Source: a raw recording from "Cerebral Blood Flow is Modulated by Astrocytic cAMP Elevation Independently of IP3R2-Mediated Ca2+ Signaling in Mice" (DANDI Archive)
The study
The authors ask whether a rise in cAMP in astrocytes, which wrap brain blood vessels, changes vessel diameter, and whether this needs calcium release through IP3R2. Across the collection they image astrocyte cAMP, astrocyte calcium or labelled plasma in mice, using light-activated bPAC, IP3R2 knockouts, startle and whisker stimulation.

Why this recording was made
It is one of several whisker-stimulation recordings and was not chosen for what it shows. An IP3R2 wild-type female mouse, 17 weeks, received 2 min of whisker stimulation; its start time is not stored. Somatosensory cortex is seen from above with a one-photon macroscope (560 nm excitation). Astrocytic Pink Flamindo brightens as cAMP rises; vessels are dark and single cells are not resolved. Left: fluorescence, fixed contrast. Right: smoothed change from the first 40 s, from -2% (black) to +2% (white), mid-grey meaning none, with each pixel's slow trend removed. The 160 frames span 0 to 636 s, about 4 s apart, each averaging 10 of every 20 raw frames (5 Hz). Motion is uncorrected; blood volume, movement and bleaching also alter brightness. Scale and whether the mouse was awake are not given.

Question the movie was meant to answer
Does the astrocyte cAMP signal in somatosensory cortex change around whisker stimulation, and if so when, where and in which direction?

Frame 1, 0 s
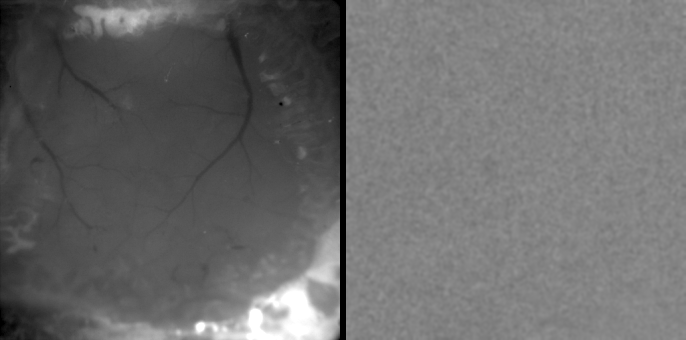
Astrocytes tile this somatosensory cortex and wrap its vessels with endfeet, and here they carry Pink Flamindo, so the diffuse glow between the vessels pools cAMP signal from many unresolved cells. The branching surface vessels look dark mainly because haemoglobin absorbs the light. The intense patches at the border of the field are probably tissue or material at the window margin, not astrocytes with high cAMP.

Whisker deflection normally excites this cortex through the thalamus, and local arterioles dilate within seconds. In other work, astrocyte cAMP rises when noradrenaline, released during arousal, acts on Gs-coupled β-adrenergic receptors, or when adenosine or bicarbonate drives cAMP synthesis, generally more slowly than astrocytic calcium. The 2 min stimulus therefore tests whether sensory drive raises cAMP locally, arousal raises it broadly, or neither does. IP3R2 is intact, so IP3R2-dependent calcium release remains available. Extra blood would absorb more light and could mimic a cAMP fall or hide a rise.

At present the cortex appears to be at baseline: the change map is nearly uniform mid-grey with only fine-grained noise, and no patch or vessel stands out, including in the close-up. Because this frame belongs to the reference period, that shows no departure from baseline, not the absolute level of cAMP.

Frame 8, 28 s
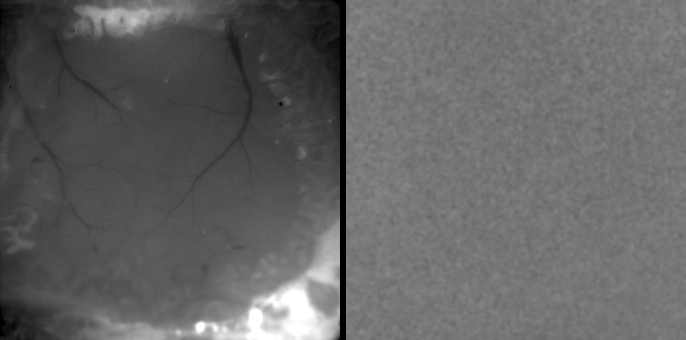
The astrocyte network shows no clear cAMP response over this first half-minute. Pink Flamindo fluorescence stays within a fraction of a percent of its reference level, wavering slightly and then dipping by 24 to 28 s. The dip spreads almost evenly across the field, including the margins outside the clear cortex, with no barrel-sized patch or vessel-centred pattern. Whisker-driven cortex would be expected to respond more locally. A small, field-wide dip fits a slow swing in blood volume or a change in illumination at least as well as a fall in astrocyte cAMP, and because these frames help define the reference, it is best treated as baseline variation.

The large surface vessel darkened faintly along its upper trunk at 4 s and had largely faded back by 8 s. That is probably a brief change in calibre or a slight brain movement, not signalling in its endfeet. The vessel tree otherwise keeps its layout, with no sustained dilation visible.

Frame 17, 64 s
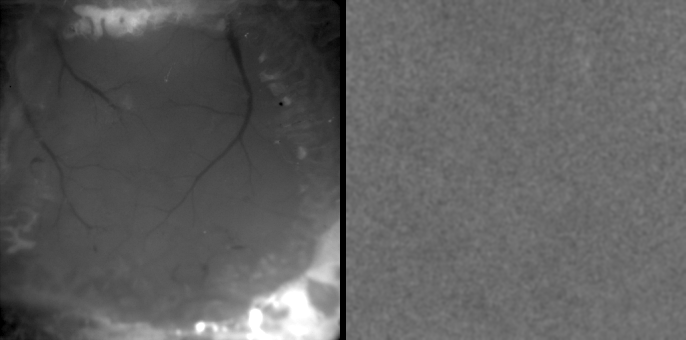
The astrocyte network still shows no whisker-linked cAMP response. Pink Flamindo fluorescence has settled about 0.2% below reference from 32 s on, wavering slightly (nearest reference at 48 s, lowest at 64 s), in the margins as well as the cortex. No barrel-sized patch emerges, so blood volume, illumination or an imperfect bleaching correction remains at least as likely as a real fall in cAMP.

The one local change is vascular: the upper trunk of the large surface vessel brightens faintly, hinted at by 36 to 40 s, clearest at 52 to 56 s and weaker by 64 s. This is opposite in sign to its darkening at 4 s. Blood there probably absorbs less light, through slight narrowing or better oxygenation, so the trunk seems to waver spontaneously. The brightening is symmetric across the vessel, which argues against a sideways brain shift; cAMP rising in endfeet along this one segment is possible but less likely. Its fluorescence image shows no obvious change in width.

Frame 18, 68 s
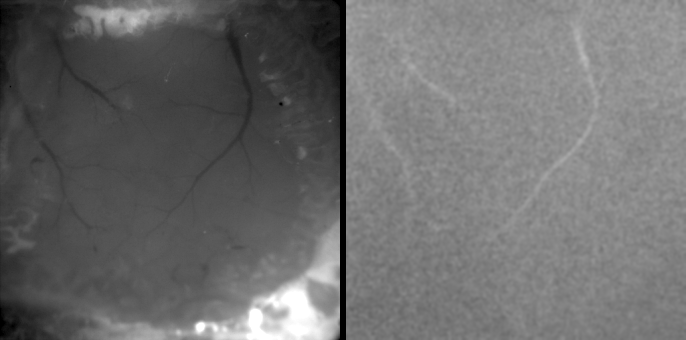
Blood in the large surface vessels has changed its light absorption abruptly and together, and whisker stimulation has very probably just begun. Within 4 s all three main trunks brighten along much of their length, the longest into its finer distal part. In four of five sister whisker recordings, from this and other mice, surface vessels brighten at this same time, which a spontaneous event would not do.

The brightening is symmetric across the largest trunk, arguing against sideways movement. If these trunks are veins, better-oxygenated blood arriving from a flow increase would brighten them, because deoxyhaemoglobin absorbs more at these wavelengths. Narrowing is less likely, since the trunk's apparent width does not fall. A cAMP rise in endfeet this fast and confined to large vessels is also unlikely.

The diffuse astrocyte signal jumps too, from about 0.3% below reference to 0.15% above, its largest 4 s step so far. It does so across most of the field, though hardly in the brightest marginal patches, with no barrel-sized focus. Involvement of separate vessel trees suggests a widespread flow or arousal response; blood can account for so fast a tissue jump, although some cAMP could be mixed in.

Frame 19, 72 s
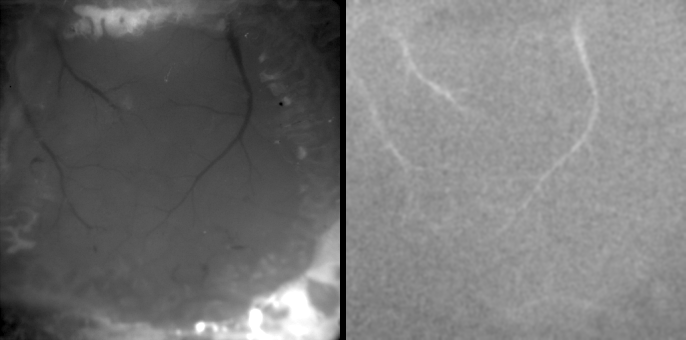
The blood change in the surface vessels has lasted into a second frame and strengthened, so it is more than a flicker. The upper part of the largest trunk remains the brightest, about 0.4% above the tissue beside it. The shorter trunk gains most, now standing out from near the window margin down into its terminal twigs, while its longer neighbour changes less. Following the branching so closely, without paired dark edges, again favours altered absorption inside the vessels over brain movement.

Better-oxygenated venous blood explains this better than narrowing, since no trunk visibly thins. Signal reaching the twigs only now may just mean thin vessels needed a larger change to clear the noise, so it does not show direction of spread.

The parenchyma climbs further, to about 0.4% above reference, a rise of 0.7% in 8 s and now outside its earlier range. The margins follow, but the brightest marginal patches rise markedly less than the cortex, so a lamp change alone does not fit, and no barrel-sized patch forms. Less light-absorbing blood probably explains much of so fast a rise. In other work astrocyte cAMP took 30 to 40 s to peak under sustained noradrenergic drive [PMC6981284], so a widespread cAMP rise could have begun but cannot yet be separated.

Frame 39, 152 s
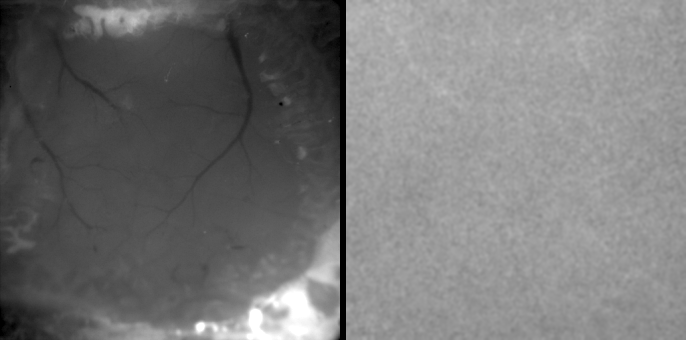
The astrocyte signal now holds a plateau while the blood change in the large vessels fades, so the two have come apart. Pooled Pink Flamindo fluorescence creeps from 0.4% above reference at 76 s to about 0.55% at 104 to 108 s, dips to 0.3 to 0.4% near 130 s and is back at 0.5% by 152 s, about 0.7% above its level before 68 s. Meanwhile all three trunks are still bright at 84 s, only the wide upper end of the largest clearly stands out by 100 s, and no trunk is distinguishable by 124 to 140 s; faint traces at 152 s are near noise.

The trunks' rise in seconds and decay over about 50 s suits an onset response of flow and venous oxygenation that adapts while stimulation, probably begun near 66 s, continues.

The plateau cannot be light lost or gained in those trunks. It is broad, slightly weaker toward the margins and without a barrel-sized patch, and its persistence is what a widespread cAMP rise would look like: in other work, 2 min of noradrenergic drive kept astrocyte cAMP raised throughout [PMC6981284]. Altered blood in unresolved capillaries could do the same, and its fast start favours at least a blood component. Detrending could also reshape a slow change.

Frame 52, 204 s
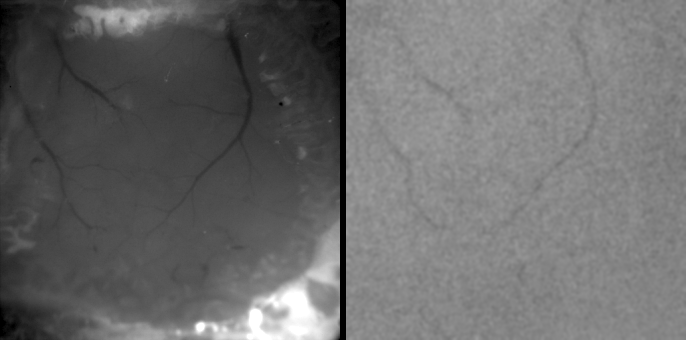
Blood in the surface vessels has now swung the other way, absorbing more light, and whisker stimulation has very probably just stopped. Nothing dark stands out up to 184 s. At 188 s the largest trunk darkens along its whole length within 4 s, its upper part as much as its distal part, together with the far part of its longer neighbour. The shorter trunk lags, joining faintly at 196 s and clearly by 204 s. If these are veins, flow has probably fallen below demand, leaving less-oxygenated blood. Dilation is an alternative, though no widening is evident, and the symmetric darkening argues against movement.

This reversal comes 120 s after the brightening at 68 s, matching the 2 min stimulus. In both other 2 min recordings vessels darken at this same time, whereas in the 30 s recordings vessel brightening is lost near 92 to 104 s. The pair therefore very probably marks onset and offset.

Astrocytic Pink Flamindo holds its plateau, peaking near 168 s at about 0.65% and still 0.4% above reference at 200 s. It drops to 0.2% at 204 s, margins included, so it outlasts the vessel offset by some 12 s. No barrel-sized patch appears. A slow fall in cAMP or more absorption in fine vessels could both start this decline.

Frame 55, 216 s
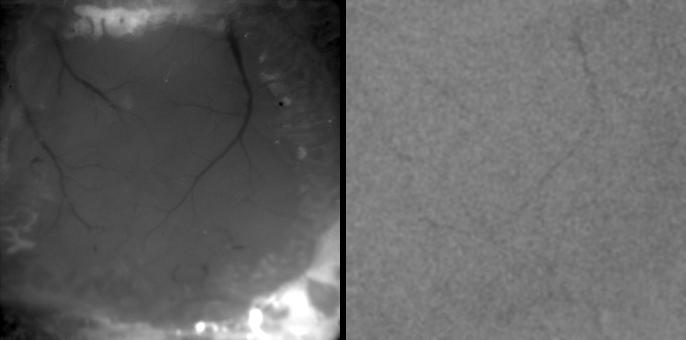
The astrocytes' field-wide plateau is ending. Pooled Pink Flamindo fluorescence falls from 0.2% above reference at 204 s to slightly below it at 216 s, having lost about half a percent in 20 s, nearly evenly and in most margins too, with no barrel-sized patch. The fall trails the probable end of stimulation by more than 10 s and is gradual, so a widespread decline in astrocyte cAMP as arousal ebbs is a real candidate. Less-oxygenated blood in the fine vessels, as in the trunks, would dim the tissue in the same way, and the two cannot be separated here.

Blood in the surface vessels is recovering unevenly. The shorter trunk is barely traceable by 208 s and most of its longer neighbour is lost by 212 s, their darkening against adjacent tissue roughly halved, while the largest trunk stays as dark through 216 s, if patchily. If these are veins, oxygenation is probably returning first where the darkening was weaker, and the drained territory of the largest trunk stays short of flow longer.

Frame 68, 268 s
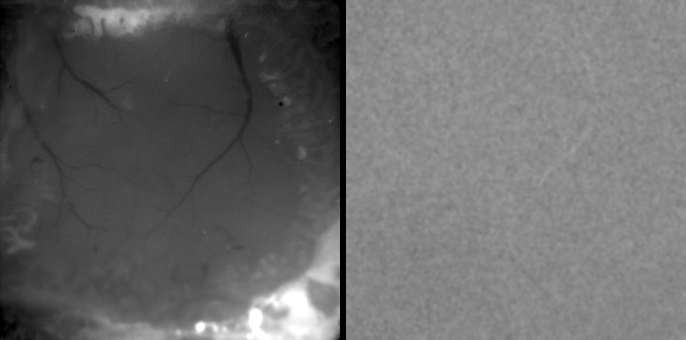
Blood in the surface vessels has now lost its extra absorption. The largest trunk is still patchily dark along its upper part at 224 s, but is back near reference from 228 s and no vessel clearly stands out up to 252 s, about 40 s after the darkening began. By 260 s that trunk is faintly brighter than reference along its length, and a weaker trace remains at 268 s. If the trunk is a vein, its blood has probably regained oxygen and slightly overshot; slight narrowing is also possible.

The overshoot is far weaker than the 68 to 72 s brightening and resembles the faint one near 52 to 56 s, so spontaneous flow fluctuation may account for it.

Astrocytic Pink Flamindo reaches its low near 224 to 228 s, about 0.2% below reference and close to its level before stimulation, then climbs to about 0.2% above by 268 s, margins included. It does not regain the plateau. The signal thus behaves like a reversible response that has ended, followed by slow baseline wandering, without a barrel-sized patch; blood and cAMP remain possible causes of the earlier plateau.

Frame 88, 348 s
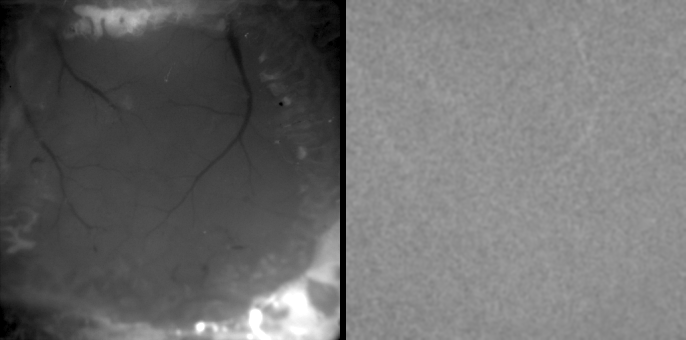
Blood in the surface vessels keeps wavering toward lower light absorption instead of settling at reference. At 280 s all three trunks brighten, most strongly the upper part of the largest. They have nearly faded by 288 s, then the largest trunk brightens again around 300 to 312 s, is traceable into its distal stretch at 320 s with faint help from the others, and weakens by 348 s. If these are veins, their oxygenation is probably rising and falling with spontaneous flow fluctuations or brief arousals; small calibre changes could contribute.

These swings build gradually and reach only about half the size of the 68 to 72 s brightening. They are not locked to the same times in the sister recordings, so they read as background vasomotion and leave the 68 s and 188 s steps standing as probable stimulus onset and offset.

Astrocytic Pink Flamindo wanders between about 0.1 and 0.35% above reference, with a shallow low from 324 to 336 s and recovery by 348 s, without a barrel-sized patch. It stays well short of the plateau held during the probable stimulus, so no second response is resolvable.

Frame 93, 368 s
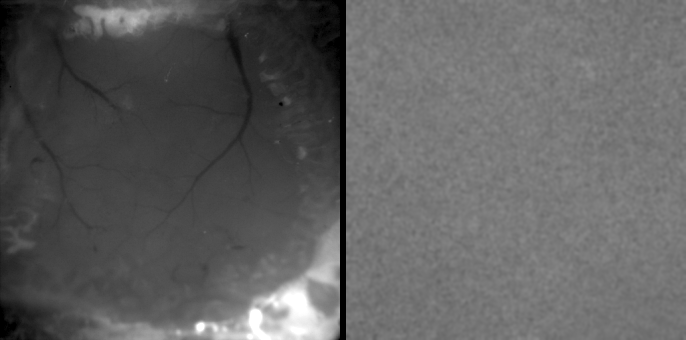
The vascular brightening is shrinking back to the upper segment of the largest trunk, then almost disappearing. That segment is weak at 352 s, reappears as a short streak from 356 to 364 s, and is barely a smudge by 368 s. The shorter trunk is hinted at only around 360 s. If these are veins, this is probably a residual fluctuation in oxygenation, most visible where the vessel is thickest; a slight calibre change or brain shift near the window margin could produce it too.

The diffuse Pink Flamindo signal, slightly above reference at 348 s, slips gradually, then drops to about reference between 364 and 368 s, by a fraction of a percent. Because the fall is nearly even, reaches the margins and has a step of only 4 s, more absorption by blood or an illumination change explains it better than falling astrocyte cAMP, which normally declines more slowly. A small cAMP component cannot be excluded, but no barrel-sized patch marks a local whisker response.

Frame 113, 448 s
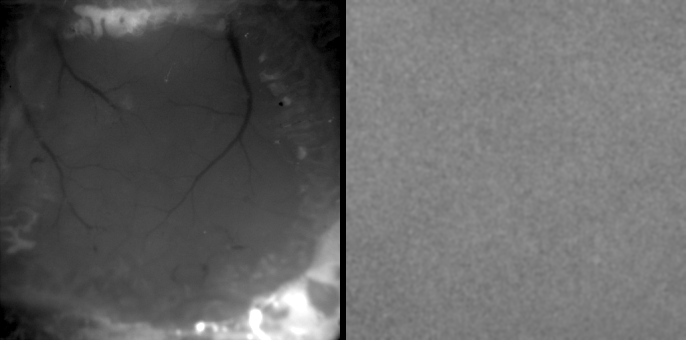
The astrocytes' pooled Pink Flamindo signal goes through a shallow, reversible dip with no sign of a local cAMP response. It stays just below reference after the drop at 368 s, sinks to about 0.2% below from 408 to 436 s, and is back just above reference by 448 s. At tens of seconds, the dip is slow enough for cAMP to contribute. However, it reaches the margins and forms no barrel-sized patch, so altered blood absorption, illumination or imperfect bleaching correction remains the simpler explanation.

The largest trunk's upper segment had not settled at 368 s: it brightens again at 380 s, persists as a narrow streak through 396 s, weakens, and returns at 412 s as far as the vessel's bend before shrinking to a small smudge by 420 s. The shorter trunk joins faintly around 388 to 392 s and 404 s. The vessels therefore stay bright while the tissue dims. Greater tissue blood volume feeding better-oxygenated blood into a vein could produce both, though a slight calibre change also fits. The brightening is symmetric across the trunk, so a brain shift is unlikely. By 448 s no vessel stands out.

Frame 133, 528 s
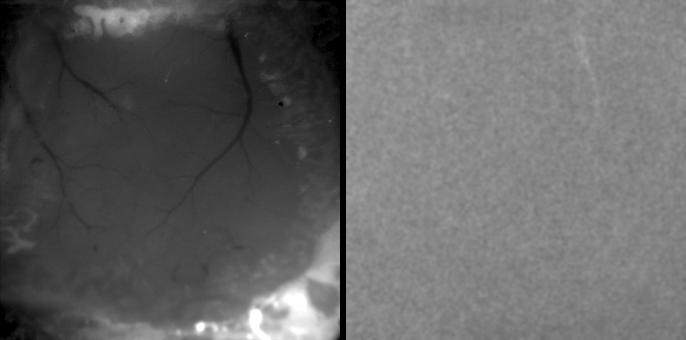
Blood in the surface vessels keeps fluctuating in light absorption while the astrocytes show no sustained cAMP response. At 452 to 456 s the largest trunk's upper segment and the shorter trunk brighten together, with a weak trace in the longer neighbour; this fades by 476 to 488 s and is lost by 500 s. The largest trunk returns weakly at 516 s and clearly by 528 s, down to the vessel's bend, this time without clear company. The first episode fits a small shared shift in flow, far weaker than at 68 to 72 s, and the second a more local change in oxygenation or calibre. Both follow the vessels' outlines, and no displacement of the vessel pattern accompanies them, so a brain shift is unlikely.

The pooled Pink Flamindo signal wavers within about 0.2% of reference, margins included: lower near 468 s, higher at 488 s, near reference from 496 to 516 s and slightly above it by 528 s. A broad, faint dimming on one side of the cortex at 500 s does not persist as a defined patch. Tissue and trunk brighten together at 528 s but diverge at 456 and 488 s, which weakens my 448 s suggestion that one blood-flow change drives both.

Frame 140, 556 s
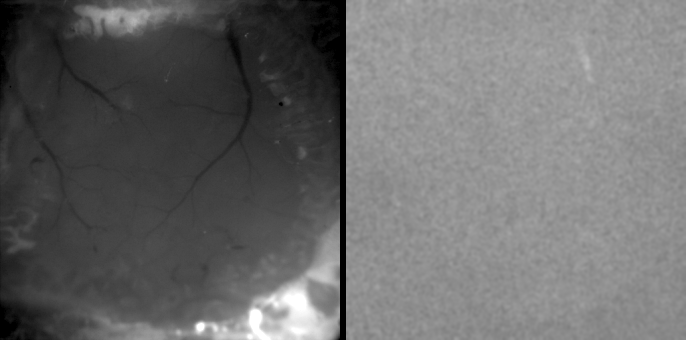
Blood in the surface vessels goes through another brief fall in light absorption, this time shared between vessel trees. The largest trunk's brightening at 528 s is almost gone by 532 s and absent at 536 s. It returns faintly at 544 s and reaches weakly into the distal stretch at 548 s. At 552 s the shorter trunk and part of its longer neighbour join, but by 556 s only a short, bright upper segment of the largest trunk remains clear.

The joint phase fits a small, widespread shift in flow, and so in venous oxygenation if these are veins, resembling a much weaker 68 to 72 s event. It tempers my purely local reading at 528 s, although the lingering segment still suggests an added local calibre change, or simply the thickest column of blood.

The astrocytes' pooled Pink Flamindo signal is slightly lower at 552 s and higher at 556 s, margins included. A reversal within 4 s and no barrel-sized patch favour blood or illumination over cAMP.

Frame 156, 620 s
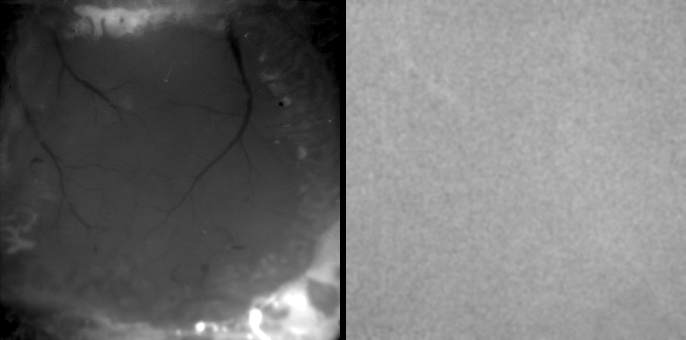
Blood in the surface vessels keeps swinging in light absorption, now in both directions within half a minute. No vessel clearly stands out at 564 to 576 s, but at 588 s the largest trunk's upper segment and the shorter trunk brighten together. Both are lost by 600 s, and at 608 s the largest trunk is faintly dark from its upper part past the bend. By 620 s that darkening is gone and only the shorter trunk is weakly bright. If these are veins, small, spontaneous rises and falls in flow and oxygenation probably continue, with calibre change a possible contributor.

The astrocytes' pooled Pink Flamindo signal drifts upward, from about 0.2% above reference at 560 s to about 0.4% from 588 to 616 s, then brightens field-wide to 0.6% at 620 s, its highest in this interval. The final lift is slightly stronger on the largest trunk's side, yet it has no barrel-sized border and reaches the margins. Its height matches the plateau held during the probable stimulus, though no stimulus is expected now, which shows that field-wide changes of this size also arise unprompted. An end-of-record detrending error could explain the drift, and less absorbing blood or illumination the last step; an arousal-driven cAMP rise is possible, but one frame cannot show that it is sustained.

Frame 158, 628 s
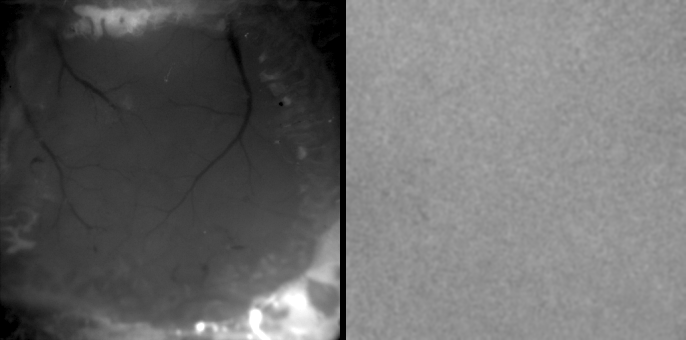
The astrocytes' field-wide brightening at 620 s was not the start of a sustained cAMP rise. Pooled Pink Flamindo fluorescence falls back at 624 s and a little further by 628 s, staying slightly above reference. The loss reaches the margins and takes most from the largest trunk's side, where the lift had been slightly stronger, and no barrel-sized patch is left behind. A fall within 4 to 8 s is faster than astrocyte cAMP usually declines, so a brief change in blood absorption or illumination fits better. It also makes the end-of-record detrending error I raised at 620 s less likely for the lift itself, since that should drift slowly rather than reverse.

Blood in the shorter trunk loses its weak brightening by 624 s, and no vessel clearly stands out by 628 s. Faint dark specks near its longer neighbour are close to noise. The vessels are thus back near reference absorption, probably between spontaneous fluctuations.

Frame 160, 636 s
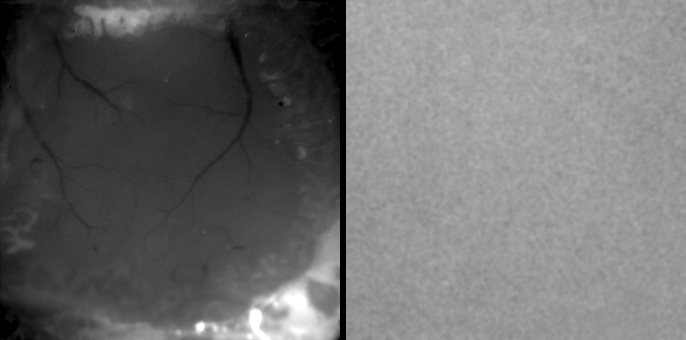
The astrocytes end the recording without a resolvable local cAMP response. Pooled Pink Flamindo fluorescence stays about 0.4 to 0.5% above reference from 628 to 636 s, with a lift no larger than its usual frame-to-frame wavering and no barrel-sized patch. Blood in the surface vessels also stays near reference absorption: no trunk stands out.

Over the whole recording, two vascular steps are clearest: the brightening of all three trunks at 68 s and their darkening from 188 s, 120 s apart. Vessels in the other 2 min recordings step at the same two times, so they very probably mark stimulus onset and offset, and later fluctuations are weaker. Between them the diffuse astrocyte signal stood on a field-wide plateau about 0.7% above its prior level, which outlived the trunks' brightening and fell only some 12 to 30 s after stimulation ended. A widespread cAMP rise would look like this, but its 8 s onset is faster than astrocyte cAMP usually climbs, unresolved small-vessel blood could produce it, and the late drift here reaches similar levels unprompted. Astrocyte cAMP therefore shows no local change in either direction, and a small, widespread increase during stimulation is possible but not proven.

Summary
Astrocytes enwrap the cortical vessels with endfeet, and their Pink Flamindo reports cAMP through light-absorbing blood, so cAMP and haemoglobin both shape the signal. Two vascular steps dominate. All three trunks brighten within 4 s at 68 s, peak at 72 to 80 s and have essentially recovered by 124 s. From 188 s they darken, the largest trunk along its whole length at once and the shorter one later, and recover by about 232 s. If these are veins, more and then less oxygenated blood probably explains this; the changes are symmetric across the largest trunk, without visible narrowing or displacement.

The pooled astrocyte signal follows a different course. It rises about 0.7% between 64 and 72 s, holds a field-wide plateau while the trunks fade, and declines from about 200 s to slightly below reference by 216 to 228 s. It forms no barrel-sized patch, and the brightest marginal patches change less than the cortex. Later, weaker vessel brightenings recur, shared at 280, 456 and 552 s and mostly in the largest trunk at 380 and 528 s, while the tissue wanders and drifts upward at the end.

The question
This movie answers the question only partly. The start time is not stored, but vessel steps recur at about 68 s in four of five sister recordings, and at 188 s in both other 2 min ones, so stimulation very probably ran from about 66 to 186 s. Around it the astrocyte signal does change: upward, across the field, within 8 s of onset, for roughly the duration of the stimulus. No local change appears in either direction, although one sister recording does show a local patch, of weaker brightening, under the same stimulus.

Whether the plateau is cAMP remains open. For it: it outlasts the trunk brightening, ends gradually, and in other work 2 min of noradrenergic drive kept astrocyte cAMP raised throughout [PMC6981284]. Against it: cAMP there took 30 to 40 s to peak, unresolved small-vessel blood could shift the signal as much, and detrending, the late drift here and unprompted swings in sister recordings are of similar size. A 30 s stimulus in the same mouse gave a shorter, smaller tissue rise, which fits a response to stimulation but not its cause.

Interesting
First, separate vessel trees step together at stimulus onset and reverse at offset, without a barrel-sized focus. I am confident of the stimulus link, less of its cause: local hyperaemia draining widely, or arousal. Dual-wavelength haemoglobin imaging with pupil, movement and blood-pressure recording would test it.

Second, the tissue plateau and the trunk response come apart after about 100 s. This could be a widespread, arousal-driven cAMP rise, or sustained change in capillary blood. Confidence in cAMP is low to moderate. A cAMP-insensitive red fluorophore in astrocytes, or a beta-adrenergic blocker, under the same stimulus would separate them.

Third, the largest trunk's upper segment repeatedly brightens nearly alone, for example at 380 and 528 s. It could have local calibre or oxygenation fluctuations, or simply the thickest blood column. Confidence is low. Two-photon diameter imaging with labelled plasma would test this.

